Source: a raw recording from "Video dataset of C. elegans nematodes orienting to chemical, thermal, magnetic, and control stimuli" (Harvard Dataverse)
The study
The authors film groups of wild-type C. elegans in chemical, thermal or magnetic gradients and in control conditions, to compare their behavioural strategies during migration.

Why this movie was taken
It is one of many assays, one movie each, made so worm positions could be tracked; it was not chosen for what it shows and may be uneventful. Nominally 20-30 day-1 N2 adults were placed in a droplet at the centre of a 10 cm square of agar; they can crawl away only once it is absorbed, at an unrecorded time. Diacetyl (0.1%) was painted along one plate edge, out of view, 25 min earlier; its direction in the image is unknown. There is no fluorescent marker: worms are small bright curves that merge when clumped and may leave or re-enter. Only the central ~36 mm is seen (about 56 µm/pixel, inferred). 360 frames, 5 s apart, about 30 min (inferred; no timestamps); undulations are unresolved. Background subtraction dims worms that stay put and leaves dark halos around clumps. Fixed lines, scratches and dark marks are taken to be plate features, reflections or pen marks.

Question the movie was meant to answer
How do the worms' positions change over time in a diacetyl gradient, and do they share any direction of movement?

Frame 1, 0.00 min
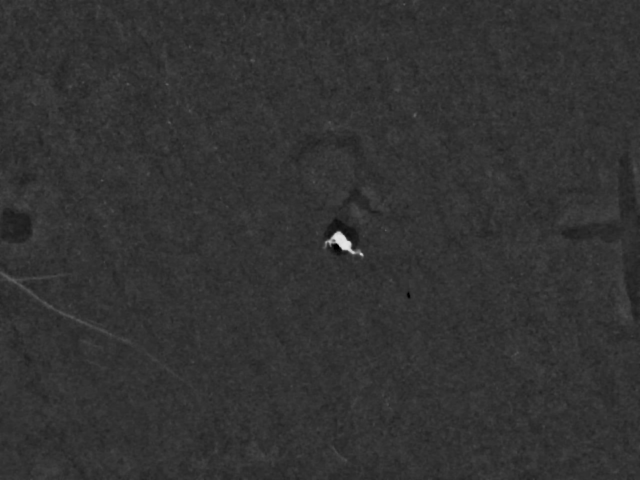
Some 20 to 30 young adult hermaphrodites, each about 1 mm long, are still massed at the release point, and none is visible crawling on the open agar. Individuals cannot be counted in the merged clump, which is only about 2 mm across. Thin projections at opposite ends are probably heads or tails of worms at its margin. Residual liquid may be holding them together by surface tension, since swimming worms get little traction until the droplet soaks in, but one frame cannot separate trapping from worms just starting to leave.

On agar, a worm crawls by passing dorsoventral bends along its body-wall muscle. From other work, diacetyl at attractive concentrations is detected mainly by the receptor ODR-10 on the paired AWA neurons in the head. AWA signals through interneurons such as AIA and AIY, suppressing reversals and sharp turns when odour rises. Worms also steer gradually toward the attractant. Together these bias a meandering search up the gradient.

The assay asks whether that individual bias yields a shared heading. The odour should already be spreading from its edge, but its direction is unknown here and the clump's elongation is no evidence of orientation.

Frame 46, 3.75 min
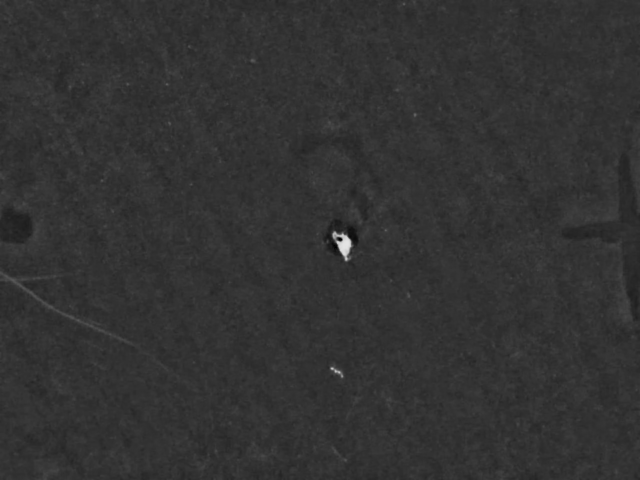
The first worm has broken free and is crawling on open agar, while nearly all the others remain massed at the release point. It appeared outside the clump between 2.50 and 3.17 min and is now about 7 mm away. If it is the same animal in both sightings, it covered nearly 5 mm in about 35 s, or roughly 0.13 mm/s. That is typical of forward crawling on agar and leaves little room for long reversals. Its body now shows several bends and lies obliquely to its path, which could reflect undulation or a turn.

The remaining worms are active: the clump keeps changing shape, and projections at its margin come and go without most becoming departures. Surface tension in leftover liquid is probably still holding them, with drainage allowing one margin worm to get traction, though mutual entanglement could also delay escape.

One worm's fairly direct run fits odour-suppressed turning, but also spontaneous dispersal, so it says nothing yet about a shared heading.

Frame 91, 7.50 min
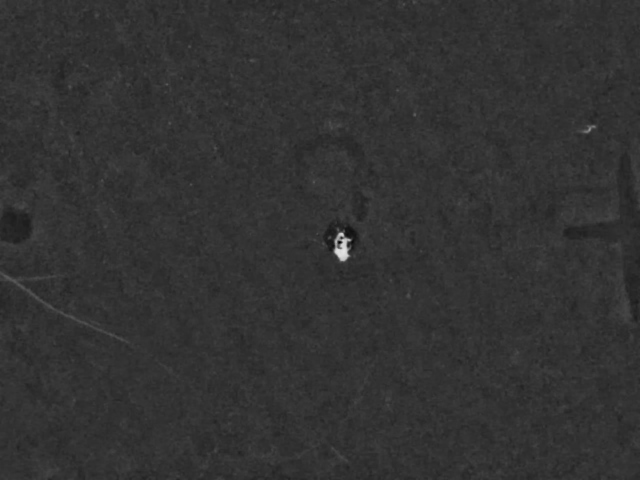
A second worm has escaped and is now about 15 mm from the release point, while most of the group stays massed. Worms at the clump's margin stretched out most around 5.00 to 5.67 min, then were drawn back in. Two bodies, probably worms, were actually clear of the clump on different sides at 5.58 to 5.67 min, and both had rejoined it by about 6.0 min. Surface tension or entanglement may still outweigh thrust at the margin, but worms that had come free also turned back, so a behavioural pull is possible too.

The first escapee turned obliquely, then dithered within about 1 mm from roughly 4.3 to 5.1 min, as in a bout of reversals and turns. It then ran off on a different course at about 0.2 mm/s and left the field near 5.5 min.

The second came free at about 6.1 min and soon reached about 0.25 mm/s, brisk forward crawling. It curved one way through nearly 100° by 7.25 min, then bent back the other way. A curve that reverses argues against a fixed bending bias, though odour-guided steering and spontaneous course changes both remain possible. The two escapees' net displacements differ by roughly 115°, so no shared heading is evident yet.

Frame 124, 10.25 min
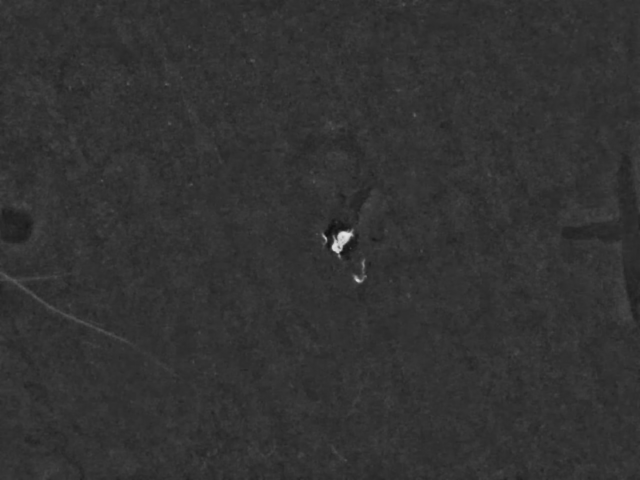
Worms at the clump's margin are now separating more often, but those newly loose are staying within about 3 mm of the release point. The group spread into several projecting bodies around 8.42 to 8.83 min, and one curled worm lay alongside it. A worm that came clear at about 8.9 min went nearly 3 mm out and had turned back to the clump by about 9.4 min. Single worms lay on two opposite sides at 9.83 min. Now one lies beside the clump and a long, hooked shape lies further out. At nearly 2 mm it exceeds one adult's length, so it is probably two worms touching.

Loosening fits shrinking liquid and improving traction, though the core has drawn compact again. The short displacements and bent postures suggest reversals and turns, or lingering capillary drag. From other work, worms just removed from food search locally with frequent turns (PMC4358340).

The second escapee left the field at about 7.7 min. A worm re-entered by the same margin at 8.42 min, probably that animal returning, and was gone again by 8.83 min. Worms are emerging on different sides, so there is still no shared heading.

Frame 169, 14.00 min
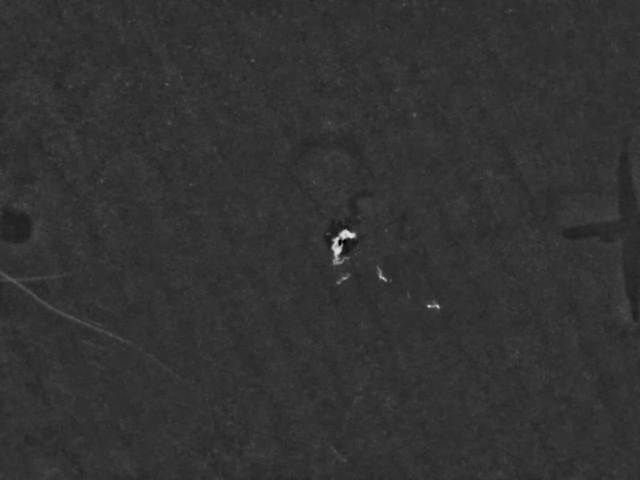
The group is loosening, and at least three worms are now clear of it, but escape still seems intermittent. From 10.83 min the compact mass opened into branched strands and loops around gaps (background subtraction may darken them), as if a thinning liquid film were binding worms side by side.

The hooked pair came apart by about 10.4 min, and both worms had rejoined the group by about 10.8 min. Two roughly parallel worms about 2 mm out at 12.17 min were back by about 12.4 min, and another single worm left and returned between 12.8 and 13.2 min. Returns by worms crawling freely at that distance suggest reversals and turns in a local search, or attraction to the group or its wetted patch, beyond capillary drag alone.

The pace changed after 13.33 min, when only one worm was clearly loose. The farthest worm left at about 13.5 min and is now about 6 mm out, a sustained forward run at roughly 0.15 mm/s. A second lies on nearly the same bearing at about 3 mm. The third, the worm already loose at 13.33 min, has instead crawled around the group's margin, keeping about 2 mm away. The two shared bearings could reflect odour, a favourable exit or chance; three animals cannot establish a shared heading.

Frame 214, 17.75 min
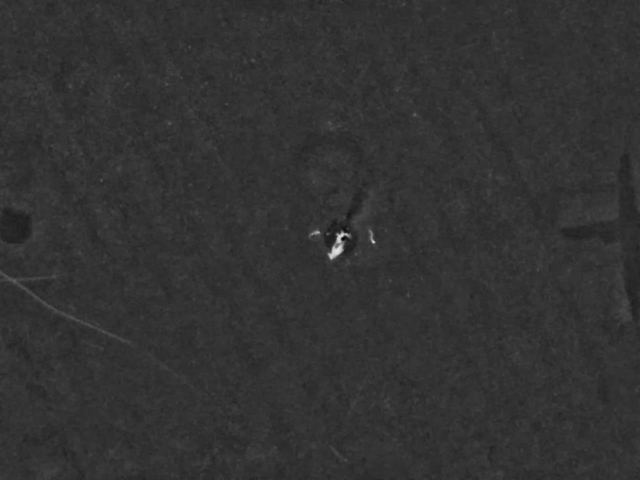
Worms are now alternating between leaving and returning, so the group is losing members slowly. The worm circling the margin rejoined by about 14.4 min. The two worms that shared a bearing did not hold it: they converged and touched, forming one hooked shape by 14.67 min, and separated again by 15.25 min. A third worm came from the clump's margin at about 14.8 min.

That third worm ran at about 0.2 mm/s, backed up by 1 to 2 mm around 16.0 min, then ran out again and left the field near 16.7 min. Such a break fits a reversal and reorientation. One of the touching pair left the field by another side around 16.4 min, on a bearing roughly 50° away. The other turned back and rejoined the group by about 16.0 min.

Several bodies ringed the clump at 16.50 min but had been drawn in by 17.17 min; now two lie loose on opposite sides. Capillary pull, local search or contact with other worms could explain these returns. The recent leavers favour the same half of the plate, which fits weak odour bias, but two or three animals could do so by chance.

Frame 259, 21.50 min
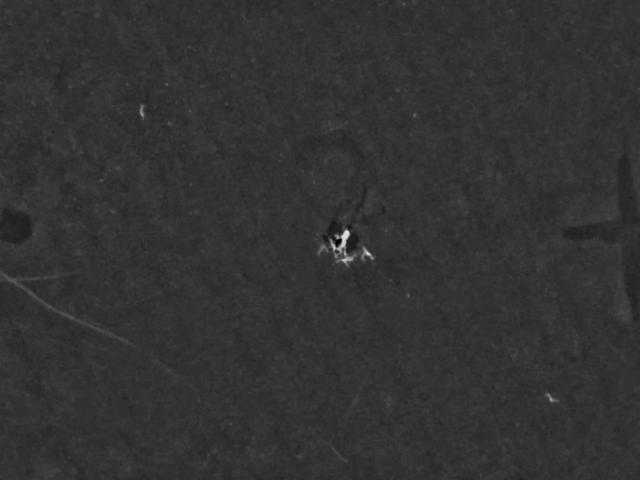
Exploration is now outward in some worms and looping in others, while most of the group stays at the release point. The two bodies loose at 17.75 min rejoined within about 10 s. At about 17.83 min a worm crawled in from beyond the field, within a few millimetres of where one had left about a minute earlier, so it is probably that escapee returning. It came no nearer than about 8 mm from the group, arced around it, then doubled back near 19.6 min, ran outward again and veered sharply by 21.50 min. Such turns fit pirouettes, the reversal-and-turn bouts known to depend on the gradient along a worm's path (PMC6249258), but undirected search would look similar.

Two worms left the opposite side together at about 18.4 min. One circled roughly halfway around the group at up to 3 mm and rejoined it by 19.67 min. The other ran out, barely moved net and looked bent between 19.67 and 20.25 min, then resumed crawling at about 0.13 mm/s. It and the returning worm now lie almost opposite each other, about 13 to 15 mm out, weakening the earlier hint of a favoured half.

The clump has reopened into strands, with several worms spread along one margin, so binding may be easing.

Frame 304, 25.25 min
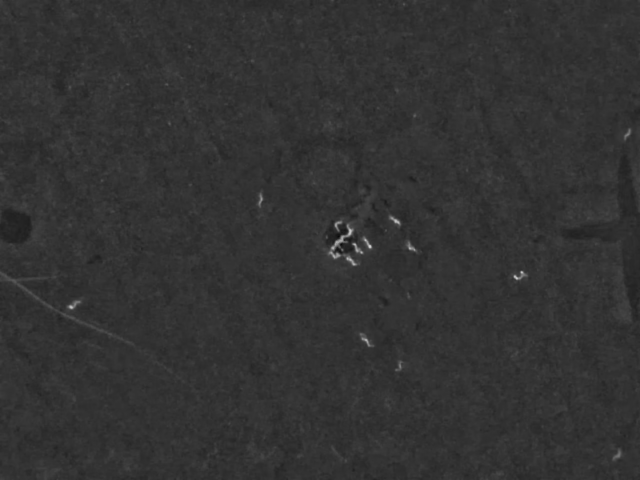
The group has just released its largest burst of worms, and its core is resolving into individual animals. About eight left between 21.8 and 24.6 min, three of them almost in file from one margin between about 23.7 and 24.2 min. Only two worms were clearly out on open agar at 21.50 min, against about nine now, though one of the nine has just crawled in from beyond the field. Others turned back close to the group, and one that left near 22.1 min ranged about 9 mm out before looping back to the group by about 25.1 min. The core has opened into thin, separate bodies. This could mean that the film binding them has weakened, with reduced food-deprived local search an alternative.

Linked sightings give runs of about 0.13 to 0.2 mm/s with slower, bent stretches between, consistent with runs broken by reorientations.

About seven of the nine loose worms lie within an arc of roughly 100°, while two are on the opposite side. Most earlier escapees ended up on the same crowded side. A favoured exit explains only part of this: besides the three in file, two left a nearly opposite margin and curved round into the arc. This is the best hint yet of a shared bias, possibly odour-driven.

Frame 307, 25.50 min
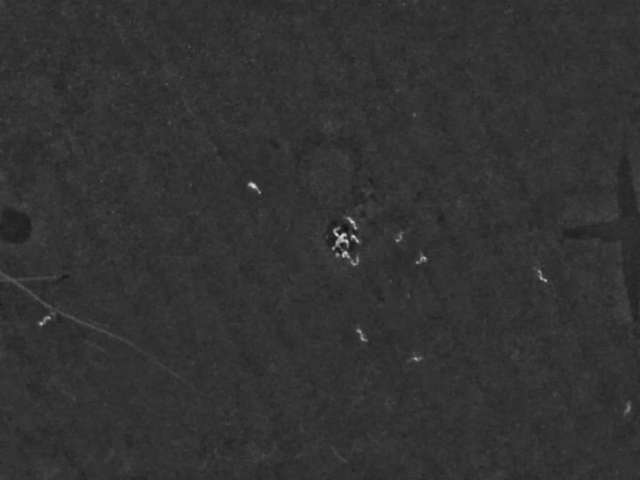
The loose worms are searching individually, with runs, slowing and turns out of step, while the group has paused in losing members. In these 15 s eight worms remain on open agar because one left the field. A worm just off the clump drew back about 0.8 mm with little change in body axis, which suggests a reversal, and others curl at the margin. Departure therefore still comes in bursts, and capillary pull or contact may persist.

The worm farthest out on the sparsely occupied side ran outward at about 0.12 mm/s, and one near the opposite margin moved at about 0.18 mm/s across the outward direction, slightly inward. Two others swung their bodies through nearly 90° while slowing, and one nearer the clump became sharply bent, probably reorienting.

The clustering in one arc is thus a bias in position that these 15 s do not show as a matching shared heading. So short a sample is mostly turns, and it can neither confirm nor exclude a weak odour bias. Several exits had fed the arc, so a common exit side alone is not a sufficient explanation.

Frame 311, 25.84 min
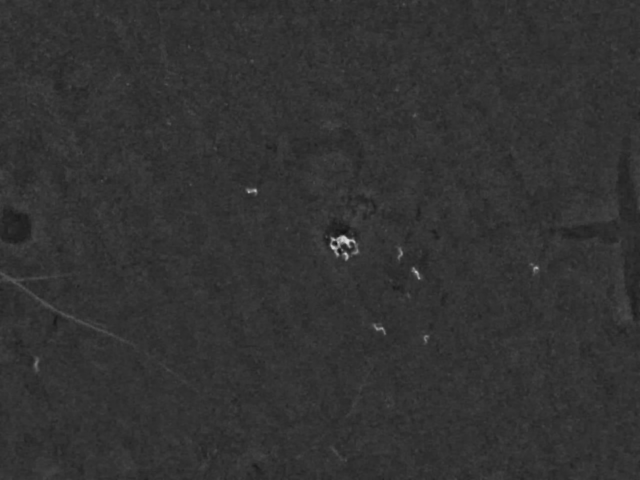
The group has drawn back together while the loose worms continue to reorient separately. Bodies spread around its margin have been pulled into a compact mesh with open loops, so none of these partial exits became an escape. Residual capillary binding, contact or attraction between worms therefore still matters, and the preceding burst did not empty the group.

Seven worms remain on open agar after one crawled out of the field. On the sparse side, one crept outward for about 1 mm, then retreated about 0.9 mm within 5 s with little change in body axis, the clearest reversal yet (roughly 0.18 mm/s). The farthest worm opposite also drew back in that step. These may be independent reversals. Vibration is possible, but other worms kept advancing.

Another stayed hooked, then moved off, consistent with a sharp turn. The outermost sparse-side worm veered across the outward direction at about 0.12 mm/s, while one opposite moved inward. No shared heading appears in these seconds.

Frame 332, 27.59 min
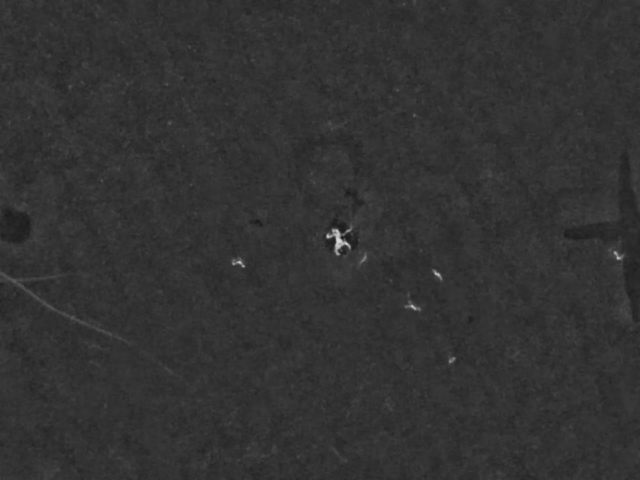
The loose worms are combining slow, turn-broken search with one sustained run, while the group has yielded no clear new escape. Six remain on open agar after the outermost sparse-side worm crawled out of the field by 26.42 min. The farthest worm on the crowded side reoriented, ran outward about 5.5 mm at roughly 0.1 mm/s, then backed or turned near the margin after 27.34 min.

Others moved only about 1 to 2 mm net, changing course repeatedly. The remaining sparse-side worm went across the outward direction, ending no farther from the group. The nearest worm apparently returned to the clump's margin and then moved just off it, though it could have swapped places with another.

Four worms on the crowded side drifted net within an arc of about 75°, a modest agreement in heading. Weak odour guidance could produce this, but so could simple outward dispersal, since three of the four had left by the same margin. The clump compacted again, then opened into branched arms, so binding or contact probably still fluctuates against thrust.

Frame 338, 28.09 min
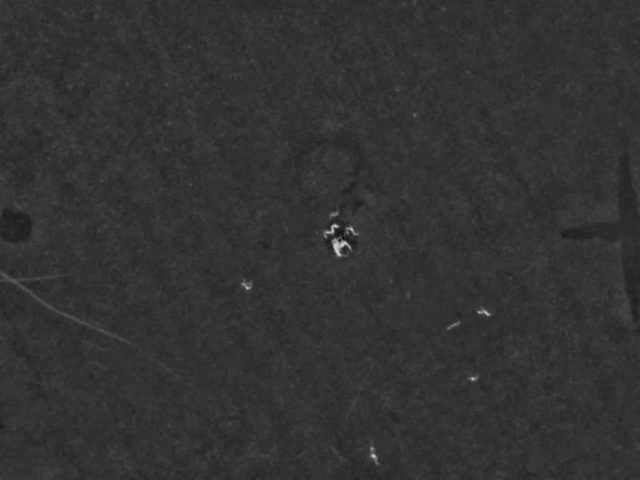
Crawling worms on the crowded side show the closest agreement in heading so far, while the group opens again with little net escape. Three of them ran about 1.6 to 3.4 mm, up to roughly 0.11 mm/s, with net headings within about 15°. All three also curved the same way, and their headings match each other more closely than their outward bearings do, so a shared exit alone explains this less well. Gradual steering by AWA-sensed odour is possible, but three worms over 30 s could agree by chance.

Another worm, probably a returning escapee, entered from beyond the field and crawled inward almost opposite to them. The sparse-side worm first shifted little, then crept about 1.4 mm across its outward direction, and the farthest crowded-side worm changed course and left the field.

The nearest loose worm rejoined the clump by 27.75 min. The clump then spread into separate strands, and a projecting body has just come free, but earlier returns make this only a possible escape.

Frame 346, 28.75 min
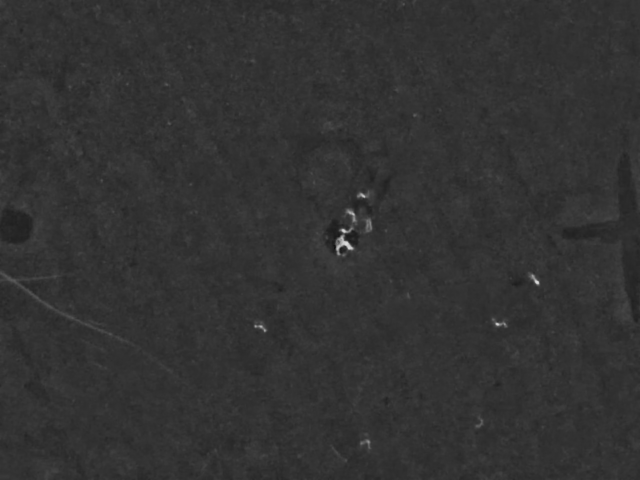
The loose worms have lost their brief agreement in heading, while one worm has escaped from the group on another side and other bodies are spreading there. On the crowded side, three worms each covered about 2.5 to 3.4 mm net, at roughly 0.06 to 0.09 mm/s, but their net headings span about 115°. Two of them veered apart between 28.17 and 28.34 min, while the third held a fairly steady run. The agreement noted at 28.09 min was therefore probably chance or very weak odour steering. The worm near the field margin first moved outward, then backed or turned inward about 1.5 mm and almost stopped. The sparse-side worm again crawled mainly across its outward direction.

The body free at 28.09 min stayed free and is now about 3 mm from the group, making it the first convincing escape in several minutes. After 28.50 min a curved body and a folded one, possibly two worms side by side, spread from the same margin, but they are still within about 2 mm of the group and similar exits have failed before. Their exit on a side away from the crowded arc fits a local weakening of capillary binding or contact, though worms may simply leave on any side by chance.

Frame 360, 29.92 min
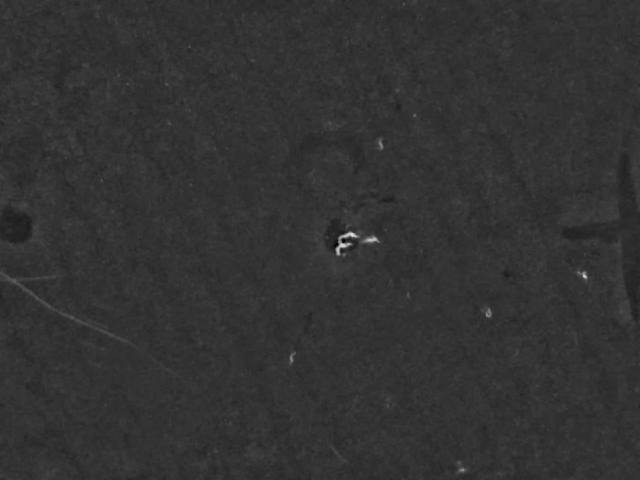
The group ends the movie still holding together, because the latest partial exits failed and only the leading worm escaped. Of the bodies that spread from one margin, one was probably drawn back by about 29.3 min. Another appears to have crawled around the group's edge from about 29.0 min, lying on the opposite margin at 29.75 min and rejoining within 10 s. A worm moving freely along the edge before rejoining is hard to explain by capillary pull alone; following the wetted edge or attraction to neighbours could contribute. A stretched body has now reached out on a third side, its escape uncertain.

The true escapee ran outward about 3 mm at roughly 0.07 mm/s, then almost stopped, probably to reorient. The sparse-side worm ended its run by moving back about 0.7 mm, a likely reversal, while two crowded-side worms ran outward and then veered. A third barely progressed, and a fourth left the field by about 29.0 min.

The net headings in this last minute point widely apart, so individual search is clear, but a shared heading is not visible here and odour guidance remains undemonstrated.

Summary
Worms leave the release point in bursts, and many that come free turn back. A thin liquid film and contact with neighbours probably hold them at the margin, but several returning worms were crawling freely 2 to 3 mm away, so local search, edge-following or attraction to the group probably matters too. Away from the group they explore by runs broken by slowing, reversals and turns. From other work, diacetyl is sensed by AWA through ODR-10, and AWA excites AIA, which helps suppress reversals when odour is added (PMC6894930); this should lengthen runs up the gradient.

At 0.00 min the worms formed one clump. Single worms escaped from about 2.9 min, and others spread at the margin and went back. The clump loosened into strands and loops from 10.83 min. The largest burst ran from 21.8 to 24.6 min, when about eight left. About nine worms were loose at 25.25 min, one of them newly arrived from outside the field. The clump drew together again by 25.84 min, so release was not a one-way process. Loose worms typically ran at about 0.1 to 0.2 mm/s, and some crawled out of view or re-entered. By 29.92 min about five worms were on open agar, a stretched body was reaching out, and a thinner remnant persisted. How many worms it held cannot be counted.

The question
The movie answers this partly. Positions change by intermittent dispersal from a central group (2.9, 13.5, 21.8 to 24.6 and 28.1 min), with worms moving inward as well as outward. Direction is not uniform: of 14 outings that reached 5 mm from the group, 11 first did so within one sector of about 110°. That is unlikely by chance if the outings are independent (about 1%), but three left almost in file, and counting those as one outing weakens it to about 4%. Repeat trips by the same worm may weaken it further. Moment-to-moment headings agree much less. Three worms matched within about 15° at 28.09 min but spread to about 115° by 28.75 min, and net movements beyond 4 mm are not aligned beyond chance. The same count gave weaker bias in two no-stimulus movies of this study and similar bias in two other diacetyl movies, too few to conclude. The movie thus shows a shared side but no lasting shared heading. Chemotaxis cannot be judged, because the source direction is unknown, identities are inferred and many worms leave the field.

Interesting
1. Partial exits repeatedly failed. About ten worms came clear and returned without going beyond about 3.5 mm, and some crawled around the group's edge first (13.25 to 14.3, 18.5 to 19.6 and 29.0 to 29.8 min). Capillary binding, edge-following or attraction between worms could each contribute. In one no-stimulus movie of this study the group also stayed largely clumped for about 15 min, so retention does not need odour. I am confident of the returns, less so of the cause. Test by varying droplet volume or drying time, and by releasing worms singly.

2. Departures clustered, with three worms leaving one margin almost in file at about 23.7 to 24.2 min. One worm's exit might open the film or leave a track that others follow, or the margin might simply have dried first. My confidence is low. Test with high-resolution video of the film edge, and compare exit times and sides with randomised ones, with and without odour.

3. Most outings favoured one side, and two worms that left a nearly opposite margin curved round to it before 25.25 min. Weak odour steering, a shared exit or a plate cue could explain this. From other work, worms without any stimulus can keep a direction over tens of minutes, but different individuals show no common preferred sector (PMC3818405). My confidence in the positional bias is moderate, and in odour as its cause low. Test with a known and rotated source, many plates and *odr-10* mutants.

